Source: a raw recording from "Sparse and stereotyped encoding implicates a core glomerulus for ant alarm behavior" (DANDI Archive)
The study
The authors image odour-evoked calcium signals in the antennal lobe, the brain's first smell centre, of living clonal raider ants (Ooceraea biroi), and ask how alarm pheromones are represented across its glomeruli and how alike this is between individuals.

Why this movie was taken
It is one of many recordings, in several ants, of alarm pheromones, general odorants or paraffin oil (negative control); it was not chosen for what it shows. A worker 98-104 days into adulthood received 0.75% 6-methyl-5-hepten-2-one, an alarm pheromone, from 2.3 to 7.3 s. GCaMP6s in olfactory sensory neuron axons brightens as calcium rises. Two-photon imaging of the right lobe; up is lateral, right anterior, but the picture may be rotated or mirrored. Left: fluorescence, dim planes brightened. Right: rise over the first two volumes, black 0% or less to white +150%; falls are not shown. 40 volumes, about 1.2 s apart, 0-47.18 s; 0.385 µm per pixel. Each frame projects 8 of 33 planes (35-140 µm deep, 15 µm apart), so depth is lost and structures between planes may be missed. Sideways shifts were corrected; depth drift and bleaching were not, and movement can cause speckle, patches or bright edges at right.

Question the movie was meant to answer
Does calcium in the sensory axons change around this odour, and if so where, when and for how long?

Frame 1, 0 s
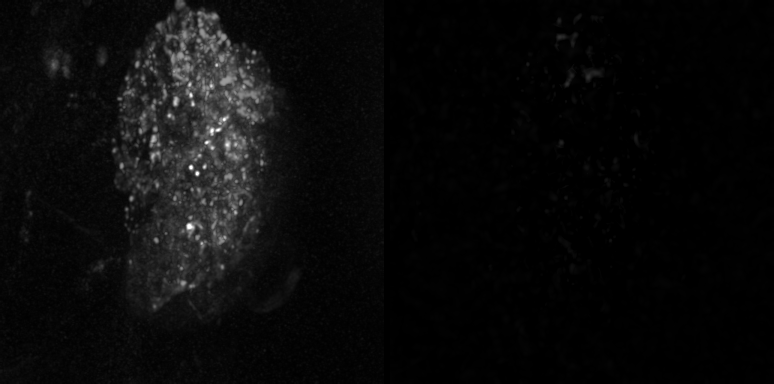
The sensory axons filling this ant's antennal lobe are at rest, about two seconds before the alarm pheromone arrives. Each olfactory sensory neuron has its cell body in the antenna and sends an axon into the lobe. In insects generally, axons whose neurons share a receptor converge on one glomerulus, where they contact projection neurons and local interneurons; clonal raider ants pack in roughly 500 glomeruli. When an odorant opens receptor channels, spikes travel to the terminals and calcium enters through voltage-gated channels, driving transmitter release. GCaMP6s reports that calcium, but only in the sensory axons, so the lobe's output neurons stay unseen.

The labelled axons form an elongated, densely packed neuropil with grainy texture and scattered bright puncta, probably axon swellings or clumps of indicator rather than active glomeruli, since resting brightness also depends on indicator amount. Individual glomeruli are hard to separate with the planes collapsed. The rise map is almost empty, with only faint patches toward the lateral end; because this volume helps define the baseline, these reflect small fluctuations or movement between the first two volumes. The experiment now asks whether 6-methyl-5-hepten-2-one recruits a few glomeruli or many, and how long their calcium stays raised.

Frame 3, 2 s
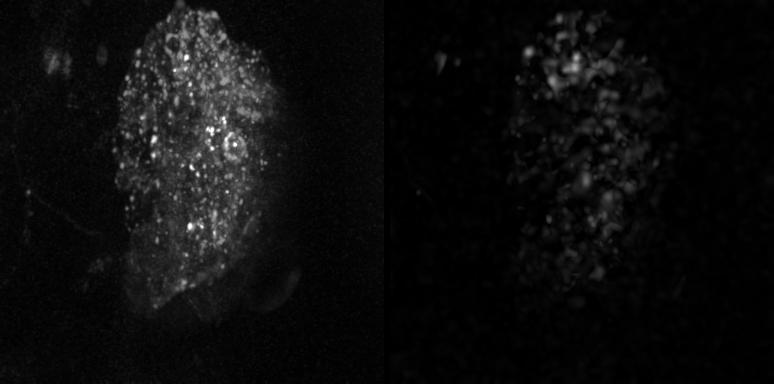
The ant's brain has probably shifted in depth just as the alarm pheromone begins to arrive, so a sensory response cannot yet be separated from movement. The axon puncta keep their arrangement through the first two volumes, then rearrange abruptly. A row in mid-lobe gives way to a different cluster, and a ring about 10 µm across, already faintly present, sharpens beside it, perhaps axons around the rim of one glomerulus. Calcium entry would brighten terminals in place; it would not replace one set of puncta with another. A thin process outside the lobe also becomes clearer, and the small patches lying apart from it appear in the rise map.

The lobe's rise is modest, speckled and widespread, strongest toward the lateral end, with a few rounder patches deeper in. The same step recurs at this moment in other recordings of this ant and of other ants, with other alarm pheromones too, so it is not chance. The ants may flinch at the odour or its delivery, although in closely related experiments a constant air stream continues as odour is switched in (PMC11265976), or the imaged depth may simply settle after recording starts. A glomerular response should give compact patches that stay in place and brighten apart from this shared change.

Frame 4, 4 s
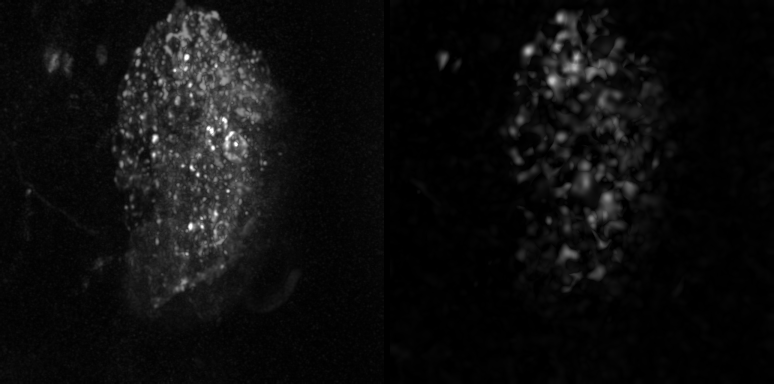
The lobe is still shifting in depth while the alarm pheromone flows, and no distinct glomerular response stands out about 1.3 s into the odour. The axons move further from their starting arrangement, and another ring comes into fuller view toward the medial end. The patches outside the lobe rise further too, which a response confined to sensory terminals would not explain. The mid-lobe ring keeps its outline and is no more raised than the lobe around it, so its axons show no separate calcium gain yet.

Within the lobe, the rise spreads and strengthens modestly. Several rounded patches near the lateral end and deeper toward the medial side stay in place and brighten, while new small ones appear along the posterior edge. Persistence during odour makes the steady patches the best candidates for calcium entry so far, but a lasting depth change would also hold them up. GCaMP6s usually brightens within a second of strong spiking, so any axons recruited by now are probably few, weakly driven, missed between planes or hidden by the motion. A fall after 7.3 s, without another rearrangement, would favour calcium.

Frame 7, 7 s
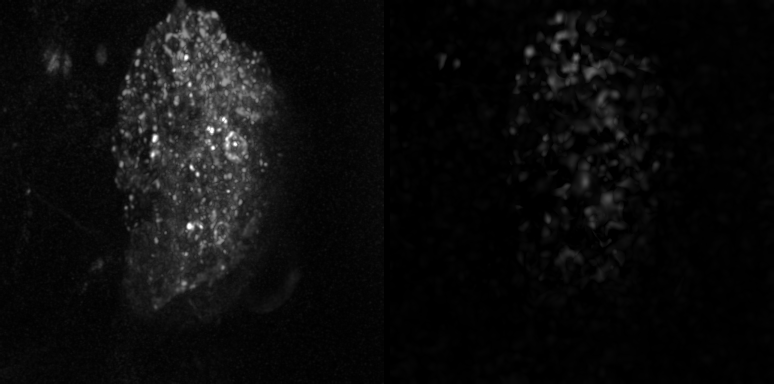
The lobe's apparent calcium rise weakens across nearly all patches at once, just as the alarm pheromone ends, and this looks more like brain movement than sensory axons switching off. The rise dips at about 5 s, recovers by 6 s, then drops by about two-fifths at 7 s, which steady odour drive would not readily explain. The patches outside the lobe dip, recover and drop with it, so a small depth wobble or another shared brightness change is the likelier cause. The imaged slice has moved partway back toward its starting arrangement, but many puncta keep the places they took at 2 s, so the brain has not fully returned.

The fall-after-odour test in my last note was too simple, because a fall shared with structures outside the lobe does not favour calcium. A few rounded patches, toward the lateral end and deeper medially, remain faintly raised. They could hold weak calcium entry, with adaptation or odour clearance adding to the decline, but the lasting depth change could also explain them. The mid-lobe ring has not yet brightened beyond its step at 2 s.

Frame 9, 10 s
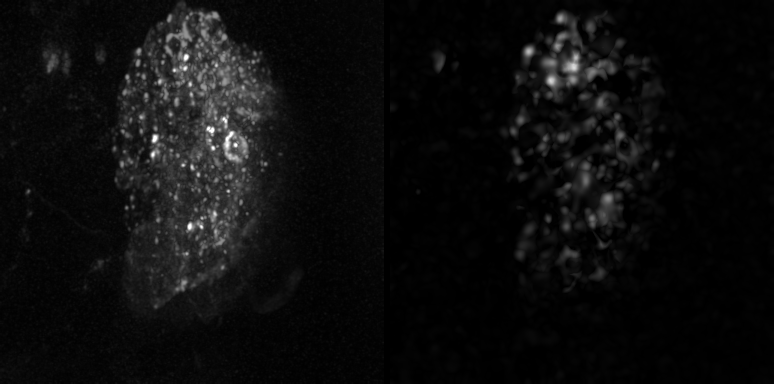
The sensory axons of the mid-lobe ring begin to brighten in place, about 1-2 s after the alarm pheromone stopped, and this may be calcium entering one glomerulus late. The ring keeps its size, outline and central punctum from 7 to 10 s, but its rim gains about 12% in fluorescence while the tissue around it stays level, and it now shows up in the rise map as an outline. Depth movement could still cause this, because the brain is moving again: the ring of axons toward the medial end loses its outline in the same interval.

The wider apparent rise also returns, strongest in a tight cluster of rounded patches near the lateral end. The cluster rises and falls with the lobe as a whole, as it did during the odour, and axon puncta and loops at the lateral tip change too, so movement is its simpler cause. The patches outside the lobe gain at 8 s, but by 10 s one persists while its neighbour weakens, so they are only a rough guide to depth.

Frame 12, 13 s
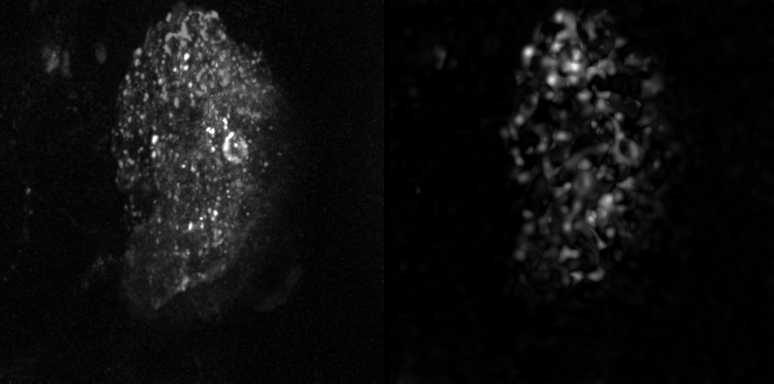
The sensory axons of the mid-lobe ring keep brightening as the lobe drifts slowly in depth, well after the alarm pheromone has stopped. The rim of the ring is now about a fifth brighter than at 7 s, most clearly on its lateral and posterior sides, while the tissue around it has not brightened. A glomerulus whose terminals take up calcium would do this, but so could a gradual change of slice, and the drift is real: the rest of the rise map fills in through outlines and curved bands, new puncta join the group toward the medial end, and loops at the lateral tip merge into a branching shape.

The lateral cluster dips at 12 s and recovers at 13 s, while the surviving patch outside the lobe fades. GCaMP6s signals usually decay within a few seconds once spiking stops, so any calcium rise still present 6 s after odour offset would need lingering odour or prolonged firing. For the cluster, which follows the lobe, a depth change explains the plateau more simply.

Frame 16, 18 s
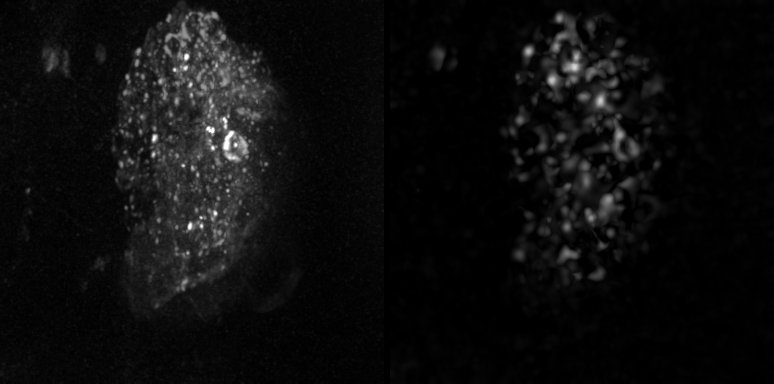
The mid-lobe ring holds its gain about 11 s after the alarm pheromone stopped, while the signal in the rest of the lobe wavers around it. From 13 to 17 s the main puncta and the ring keep their places, and the lobe's rise dips, peaks at 16 s and drops again. The ring's rim brightens slightly by 16 s and then stays level through that drop, so its signal is separating from the flicker shared by its neighbours. That favours a lasting calcium rise in this glomerulus, although a persistent change of slice is still possible.

The shared flicker suggests small brain movements, so the slow drift I proposed at 13 s looks less apt than wobble around a displaced depth. At 18 s the axons at the lateral tip separate again into loops and the patch outside the lobe recovers, so the imaged depth has probably shifted once more. One compact patch just medial to the lateral cluster brightens in this same volume. It could be spontaneous calcium entry, but its timing favours movement. The cluster itself fluctuates with the rest.

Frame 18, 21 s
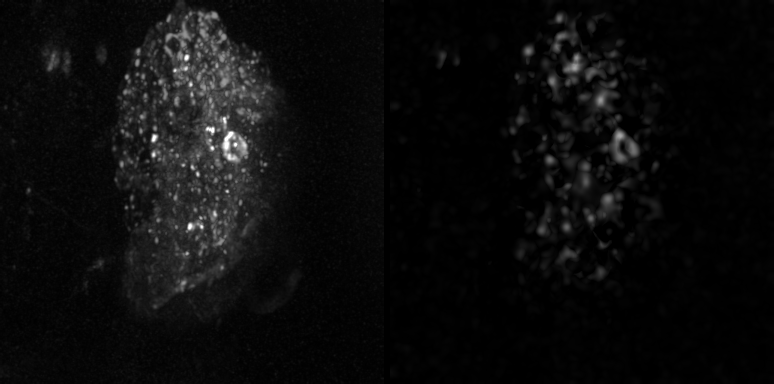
The mid-lobe ring goes on brightening while the apparent rise subsides across most of the lobe, about 13 s after the alarm pheromone stopped, so its axons probably hold raised calcium. Between 18 and 21 s the lateral cluster and many scattered patches weaken together, and the patch outside the lobe fades with them. The brain has probably moved back close to the depth it had between 5 and 8 s, because the puncta around the ring match that arrangement again. At that earlier time the rim of the ring was about a quarter dimmer, so the slice alone does not readily explain its gain.

In many insects sensory terminals crowd the glomerular rim, so calcium entry there would brighten a ring and leave its centre dark in the rise map, as seen here. A ring at the same place also brightens after this odour in another recording of this ant, but not after 4-methyl-3-heptanol. A late, lasting rise in one glomerulus is therefore the best reading, although its delay past odour offset is unexplained. A small patch posterior to the ring appears at 19 s, and the compact patch that brightened at 18 s fades gradually with its neighbours.

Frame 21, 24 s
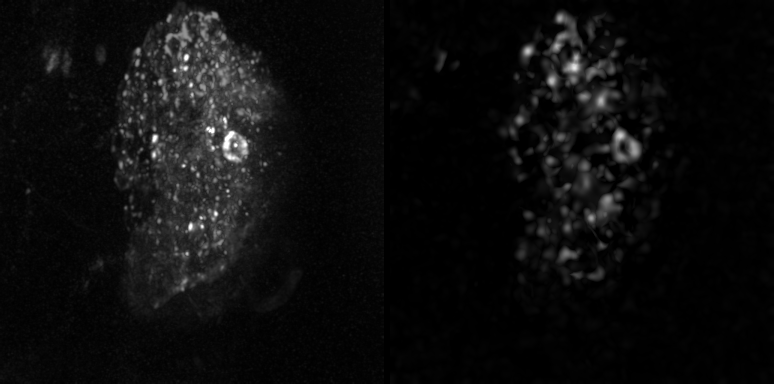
The sensory axons of the mid-lobe ring brighten a little further about 17 s after the alarm pheromone stopped, while the lobe around them probably wobbles between depths it has visited before. The rim gains again by 24 s and stays raised through swings that lift and lower the other patches, which fits sustained calcium in one glomerulus better than a repeating slice.

At 23 s the loops at the lateral tip merge into a branching shape while the patch outside the lobe fades. The same pairing occurred around 13 s and reversed at 18 s. New patches along the posterior edge at 23 s also fit a different slice through the axons. The compact patch just medial to the lateral cluster brightens at 22 s, dims at 23 s and recovers by 24 s, in step with the patch outside the lobe, which weakens my suggestion of spontaneous calcium entry there. The lateral cluster gains slightly, so the subsidence of the lobe I described at 21 s was not a lasting decline.

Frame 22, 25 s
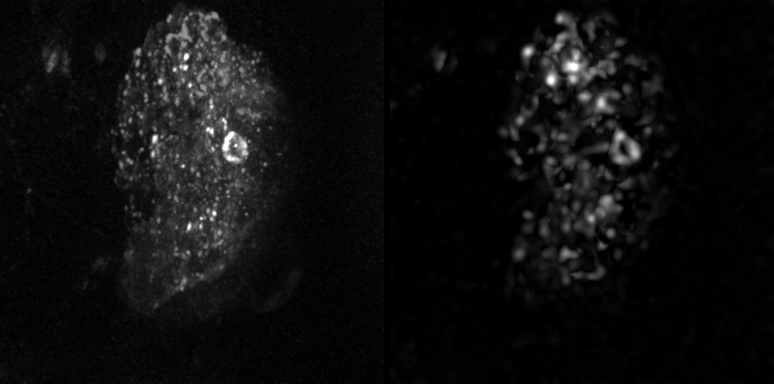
The sensory axons of the lateral cluster reach their strongest apparent rise in recent volumes, about 18 s after the alarm pheromone stopped. Because the gain has lasted only one volume so far, it is not yet a calcium event. Two compact patches there brighten in place toward the top of the scale, as local calcium entry would, perhaps from spontaneous firing. Smaller patches along the posterior edge and toward the medial end also strengthen, however, and more puncta appear in the medial group, so a slight change in depth remains the simpler cause.

The mid-lobe ring barely changes, which argues against a uniform brightness change across the lobe. A band reaching the ring from the posterior side lengthens, probably because more of one axon bundle now lies in the imaged plane. Outside the lobe, one patch persists while its small neighbour fades, so those structures neither clearly follow the cluster nor rule out movement.

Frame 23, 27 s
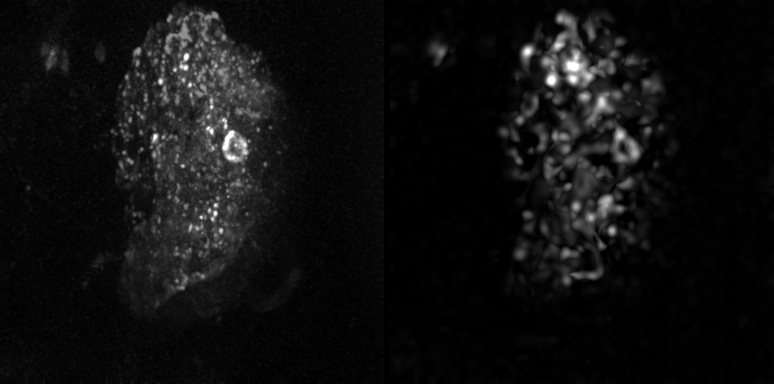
The lateral cluster of sensory axons holds and extends its apparent rise into a second volume, about 19 s after the alarm pheromone stopped, so the gain at 25 s was more than single-volume flicker. Its compact patches brighten in place and their medial neighbour joins them. Continued spontaneous firing could do this, because GCaMP6s sums calcium over successive spikes, but such a late start does not suggest an odour response.

Movement still explains the cluster better. The rise grows across the whole lobe in the same volume, a separate patch on the posterior edge brightens too, the band reaching the mid-lobe ring becomes more continuous, and the medial group of puncta changes again, as if another slice of the same axons were being imaged. The ring stays level while almost everything else gains. Its steadiness through a depth change suggests that its brightness is set mainly by its own axons, probably by calcium already raised there.

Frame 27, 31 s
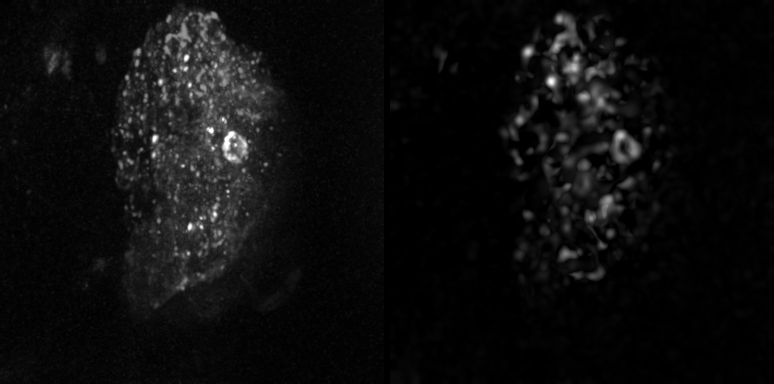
The lateral cluster of sensory axons loses about half of its apparent rise in a single volume, about 24 s after the alarm pheromone stopped, and the imaged depth has probably jumped back close to where it was at 23-24 s. The cluster peaks at 28 s and stays strong through 30 s, then collapses by 31 s, leaving one compact patch bright. GCaMP6s could decay this fast after firing stops, but patches across the lobe fall in the same volume. The medial puncta also rearrange, with a new bright pair, and the loops at the lateral tip change shape, so different axons now lie in the imaged planes. This weakens the spontaneous-firing explanation I kept open at 27 s.

The mid-lobe ring loses little. Its rise slips modestly while its rim keeps nearly the same fluorescence and looks rounder and more complete, so neither bleaching nor a uniform brightness drop explains the fall. A ring that survives so large a change of slice supports lasting calcium in its axons. The patch outside the lobe had mostly faded by 30 s, before the cluster, so the two do not move in step.

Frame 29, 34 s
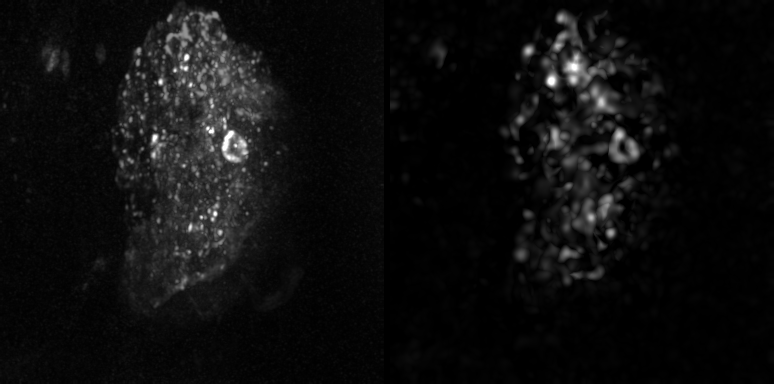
The lateral cluster of sensory axons regains much of its apparent rise in one volume, about 27 s after the alarm pheromone stopped, and the brain has probably moved back toward the depth it had at 25-27 s. The cluster weakens further at 33 s, then two of its compact patches brighten sharply in place at 34 s. Renewed firing could raise GCaMP6s that quickly, but patches toward the medial end and along the posterior side gain in the same volume, and the patch outside the lobe recovers too. The bright medial pair seen since 31 s also breaks up into a different set of puncta, so the slice through the axons has changed. This quick rebound further weakens the idea that the cluster's drop at 31 s was calcium decaying after firing.

The mid-lobe ring follows the same dip and rebound, but far more gently: its rise slips at 33 s and recovers at 34 s, while its interior opens and loses puncta. A small slice effect therefore rides on a signal that stays well above its level during the odour, as expected if its axons hold raised calcium.

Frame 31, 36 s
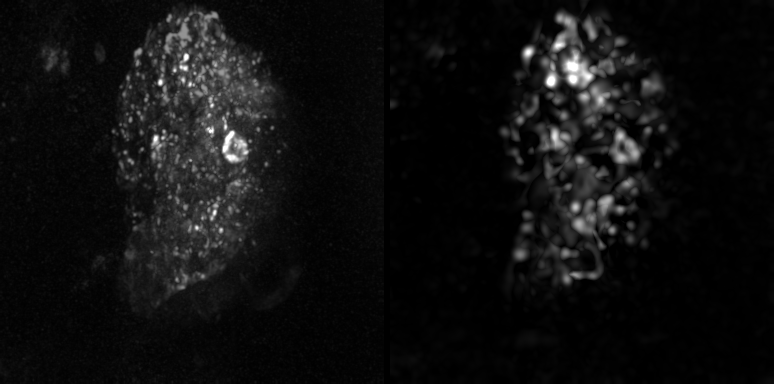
The sensory axons outside the mid-lobe ring show their broadest apparent rise since about 30 s, some 29 s after the alarm pheromone stopped, but the brain has probably jumped in depth rather than the axons firing together. The lateral cluster loses about a third of its rise at 35 s, then at 36 s several of its patches brighten in place to near the top of the scale. In that same volume, patches gain along both the anterior and posterior sides, including the posterior group across the lobe from the ring, and a thin curved line sharpens near the medial end, as expected when edges of axon bundles enter the imaged planes.

The loops at the lateral tip merge into a branching shape while the patch outside the lobe fades, and the whole arrangement resembles that of 28-30 s, when the cluster was also strong. The lobe has therefore probably returned to that depth. The mid-lobe ring thickens on one side but gains little, so this jump barely touches its raised signal. Spontaneous calcium entry could add to the cluster's gain, but cannot be separated from this movement.

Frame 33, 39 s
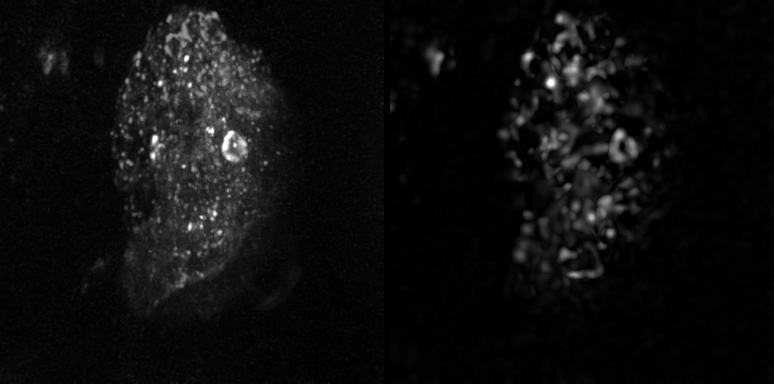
The sensory axons of the lateral cluster lose about half of their apparent rise again, about 31 s after the alarm pheromone stopped, and the brain has probably jumped back toward a depth it occupied earlier. The cluster weakens slightly by 38 s, then its patches collapse within one volume, leaving a single compact patch near the top of the scale. GCaMP6s could fade that fast after firing, but patches across much of the lobe fall too, while the patch outside the lobe, already gaining at 38 s, brightens strongly.

The mid-lobe ring becomes rounder with a dark centre and keeps nearly all its rim brightness, and a band reaching it from the posterior side reappears. Loops at the lateral tip separate, and one posterior group of puncta brightens as others fade. A lone surviving patch with a more complete ring also marked the drop at 31 s, so a similar slice through the axons explains both falls of the cluster better than calcium decay. The surviving patch could hold sustained calcium, or its axons may simply change little between these depths. The ring's persistence through a second such jump again favours calcium there.

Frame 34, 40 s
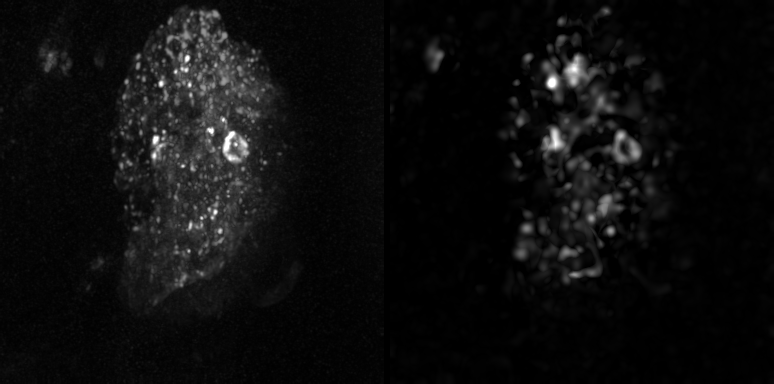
The brain probably moves to a depth it has not held before, about 33 s after the alarm pheromone stopped, and the sensory axons change patchily within one volume. The arrangement of axons now matches no earlier one closely. The axons at the lateral tip and a posterior patch near them lose most of their rise, and the band reaching the mid-lobe ring thins and breaks up, while the ring itself holds.

The posterior group of puncta, across the lobe from the ring, rises again and more strongly. It had already brightened at 34 and 36 s and dipped at 39 s, so this is a return rather than a first recruitment. Its main puncta keep their places as neighbouring strands come up, which allows calcium entry, but its timing with the lobe-wide change favours a new slice. In the lateral cluster, the surviving patch stays near the top of the scale while its anterior neighbour brightens in place, a partial rebound like the one at 34 s. Local firing could do this, and the patch outside the lobe dims by about a third, so one shared brightness change does not account for everything.

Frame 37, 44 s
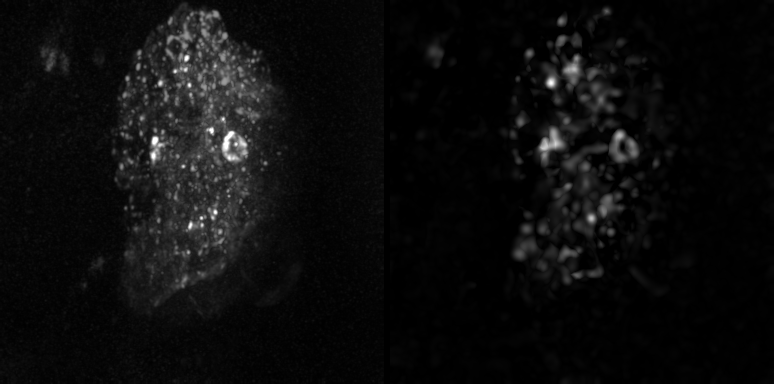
The sensory axons settle into a quieter, slightly weaker pattern about 36 s after the alarm pheromone stopped, with no new glomerular response. In the lateral cluster, the surviving patch and its anterior neighbour dim gradually from 40 to 44 s rather than collapsing in one volume as at 31 and 39 s. Slow calcium clearance could look like this, but so could a gentle depth drift.

The patch outside the lobe nearly vanishes at 41 s, returns at 42 s and weakens again, while the cluster changes little in step, so it is a poor guide to the cluster's depth. The posterior group stays raised for the whole interval, so its gain at 40 s was not brief flicker, yet its outline keeps changing and a second lobe brightens by 44 s, which still favours a different slice through those axons. The ring holds, and the band reaching it becomes continuous again, probably as its axon bundle re-enters the imaged plane.

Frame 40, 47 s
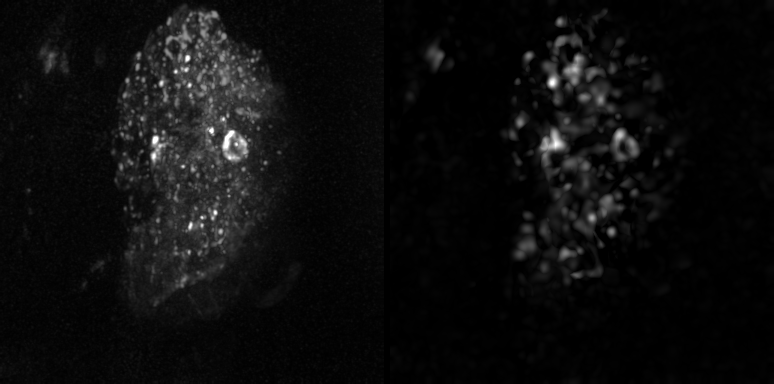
The sensory axons of the mid-lobe ring end the recording still bright, about 40 s after the alarm pheromone stopped, and they are the strongest candidate here for an odour-evoked calcium rise. The rim has dimmed only slightly from its peak, while the tissue around it stays dim. Calcium entry that outlasts a five-second odour by this long is unexpected for GCaMP6s, whose signal should decay within seconds, so it would need odour lingering on the antenna, prolonged firing or calcium that clears slowly. However, the ring kept its brightness through several changes of slice, and a structure at the matching place brightens after the same odour in other ants, so depth alone explains it poorly.

Elsewhere nothing can be tied to the odour. The lateral cluster dims at 45 s and recovers by 46 s, while the patch outside the lobe does the reverse; at 47 s both are raised, along with faint patches along the anterior edge. Such swings suggest continued small movements in depth, and the cluster's rebound argues against slow calcium clearance there, which I considered at 44 s. The posterior group stays raised, most simply because the lobe never returned to its baseline depth. A weak or sparse response during the odour itself remains possible, because the shift at its onset could have hidden it.

